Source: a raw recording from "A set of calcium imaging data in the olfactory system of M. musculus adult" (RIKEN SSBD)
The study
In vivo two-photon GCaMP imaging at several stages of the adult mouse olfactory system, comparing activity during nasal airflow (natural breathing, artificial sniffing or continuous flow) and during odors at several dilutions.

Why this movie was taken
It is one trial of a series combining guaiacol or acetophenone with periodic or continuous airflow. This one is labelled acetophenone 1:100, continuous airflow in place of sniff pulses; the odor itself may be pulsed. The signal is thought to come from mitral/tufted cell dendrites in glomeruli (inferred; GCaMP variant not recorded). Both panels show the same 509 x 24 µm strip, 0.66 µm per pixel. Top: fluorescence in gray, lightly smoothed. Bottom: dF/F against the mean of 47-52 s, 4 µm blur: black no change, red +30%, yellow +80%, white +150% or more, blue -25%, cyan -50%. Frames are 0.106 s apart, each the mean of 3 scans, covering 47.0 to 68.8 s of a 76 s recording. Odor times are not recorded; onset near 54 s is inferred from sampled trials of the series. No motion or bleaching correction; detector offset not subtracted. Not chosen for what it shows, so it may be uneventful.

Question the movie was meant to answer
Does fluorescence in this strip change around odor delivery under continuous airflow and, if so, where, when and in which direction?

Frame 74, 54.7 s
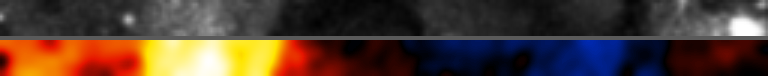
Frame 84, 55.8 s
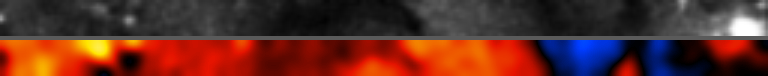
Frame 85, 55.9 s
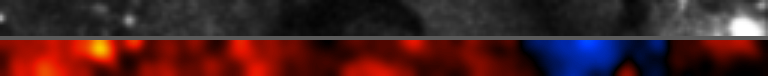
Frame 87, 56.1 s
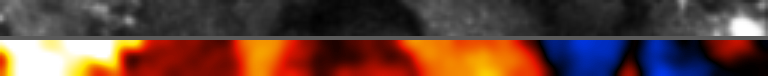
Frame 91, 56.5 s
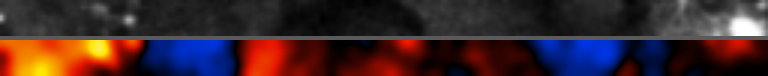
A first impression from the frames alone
One narrow glomerular band passes through excitation, suppression and a seven-second unpatterned off-response. Frames: the band bursts ever more weakly (about +80% at 56.0 s, +60-70% at 56.6 s, +40-45% at 57.3 and 57.8 s, +10-15% near 59 s), lies near -20% at 60.8 s, crosses above baseline by 61.7-61.9 s, holds about +40 to +50% up to about 65.3 s and fades to about +12 to +15% by 68.8 s. Its off-response has no 0.6 s rhythm, while its neighbour stays deeply suppressed. Established: off-responses opposing odor responses are known in mouse glomeruli. Inference: growing inhibition may mask drive during the pulses and lift afterward, or tonic airflow-driven input may rebound. Excitation, suppression and rebound in one tuft could signal odor offset.

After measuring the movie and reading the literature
One odor-driven glomerulus fades, then rebounds after odor
In one trial, a narrow patch of likely output-neuron dendrites in the mouse smell centre answered ten odor puffs more and more weakly, dipped below its resting level, and then brightened again for at least seven seconds after the puffs stopped, while the patch beside it stayed dark.

Untested at the outset: there is no second acetophenone trial, so recurrence, the reader's own refutation test, could not be run; nor could duration, dilution or receptor-axon tests. The cause is open.

What is seen is one band in one trial. In movie 58 (acetophenone 1:100, continuous airflow) a band about 24 um wide answers ten pulses 0.60 s apart with peaks falling from +111% to about -6%, reaches -22% at 60.7 s, crosses baseline near 61.7 s, climbs to +46% at 64.8 s, and is about +14% when the excerpt ends. Its 3 s mean reaches +38% after odor; no pre-odor stretch of five movies exceeds +3.4%. A dip followed by a rise is found in 2 of 32 tiles here, both on this band, and in 0 of 128 in four guaiacol movies of the same field. Those differ in odor and dilution; they exclude a fixed-time artefact but are not repeats.

The fade and late rise are firm. The dip is weaker: it grades away from the deeply suppressed neighbour, and removing an assumed half of that neighbour's trace nearly abolishes it, while the rise grows. Three-scan averaging, blur and the narrow strip could merge layers but could not make a seven-second rise. The missing rhythm says little, because airflow is continuous and the band has none before odor.

My preferred account, at about 40%, is inference: receptor neurons feeding this glomerulus adapt or block, then recover as odor clears. The band and its neighbour rise earliest of seven patches, and both fade. Several results go against it. Most latency gaps are below one frame. The band is not the most strongly driven patch. Only one of the two fading patches rebounds. Guaiacol drives other patches harder without fade and rebound. The left-hand signal gives no sign of lingering odor. Receptor silencing was strong only in knockouts (PMC7198493). Release from bulbar inhibition is almost as likely (35%); its weak points are the four-second delay to peak and the silent neighbour. A chance event (15%) cannot be excluded from one trial, and the step at 62.4-62.7 s fits it.

Off-responses of mitral cells (PMC4219419, a check, the nearest paper opened) and of juxtaglomerular cells (PMC3578271) are in print. Left as new is the sequence in one glomerular band: fading pulses, then slow rebound, for one odor. The probable source paper, Iwata et al 2017, could not be opened and may show it. I score it as one clear example of a known kind, mechanism undecided.

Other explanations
1) Release from bulbar inhibition, or intrinsic rebound of mitral/tufted cells (about 35%). For: rise begins about 1 s after the last pulse; a dip precedes it. Against: peak comes about 4 s after the last pulse and lasts >7 s, slow for intrinsic rebound (inference); the more suppressed neighbour does not rebound; the dip may be partly spill; suppressed M/T calcium nearly always came with suppressed glutamate in PMC8059884. 2) Spontaneous or state-linked event after odor (about 15%). For: one trial; fastest jump 0.25 in three frames at 62.69 s against pre-odor sd 0.05; an isolated +22% event in the band at 53.1 s in movie 64. Against: 0 of 5 pre-odor periods and 0 of 4 guaiacol post-odor periods hold a 3 s mean above +4%, only about 37 s of pre-odor time. 3) Two structures merged in depth, one suppressed and one off-responding (about 8% as the whole account; a likely contributor to the dip). Against: pulses and late rise peak in the same columns (x 256-263). 4) Motion, focus, bleaching or display (about 2%): drift about 1 px during pulses, 0.3-0.4 px afterwards, no clipped pixels in the band and no repeated frames.

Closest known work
Nearest, opened at passages: PMC4219419: mitral cells in anesthetized mouse 'occasionally showed off-responses' (citing Davison and Katz 2007; Kato et al 2012); none in almost 1000 external-tufted-cell/odor pairs. Same: output-cell off-response. Left as new: one glomerular band that fades across ten pulses and then brightens slowly for >7 s, for one odor, seen once. PMC3578271 (opened): juxtaglomerular OFF cells whose latency follows odor duration; other cell class. PMC8059884 (opened): glutamate onto M/T dendrites adapts more at high concentration; biphasic excitation/suppression in 3.5% of pairs; no rebound found in passages read. PMC7198493 (opened): repeated odor or puffs silence OMP-knockout receptor neurons; candidate mechanism, not a bulb rebound. PMC5890244 (opened): acetophenone is an M72 ligand; no offset passage found. PMC3610170 (opened): apparent offset responses in awake mice explained by sniff bursts. PMC6397952 (abstract only): M/T cells responding to concentration decrements, compared there with OFF selectivity.

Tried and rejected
Drift and focus; clipping and repeated frames. Clock-time event: absent in four guaiacol movies. Failing delivery: ten even pulses at x 440-520. Spill from the neighbour: wrong sign for the rise, but could account for much of the dip. Absence of rhythm as evidence: dropped; periodic-airflow movies show the measure detects a rhythm in this band (0.07-0.09). Strong drive as sufficient cause: contradicted by guaiacol patches; 'first and strongest' in my first draft is withdrawn. Display: each frame averages 3 scans (0.106 s), about 5.7 frames per 0.60 s pulse, so averaging blunts peaks but cannot make a 7 s rise; the 4 um blur softens edges; the strip is a 24 um excerpt of one plane, so depth overlap stays possible; the gray panel exaggerates the rise (about +116%) because black is subtracted, so colour-panel values are used. A colour-panel baseline of 47-52 s cannot create the rise, as the gray panel shows it too. The excerpt ends at 68.8 s, so the end of the response is unseen. NMF shows a band-centred component that fades and returns; it cannot go negative, so it does not test the dip.

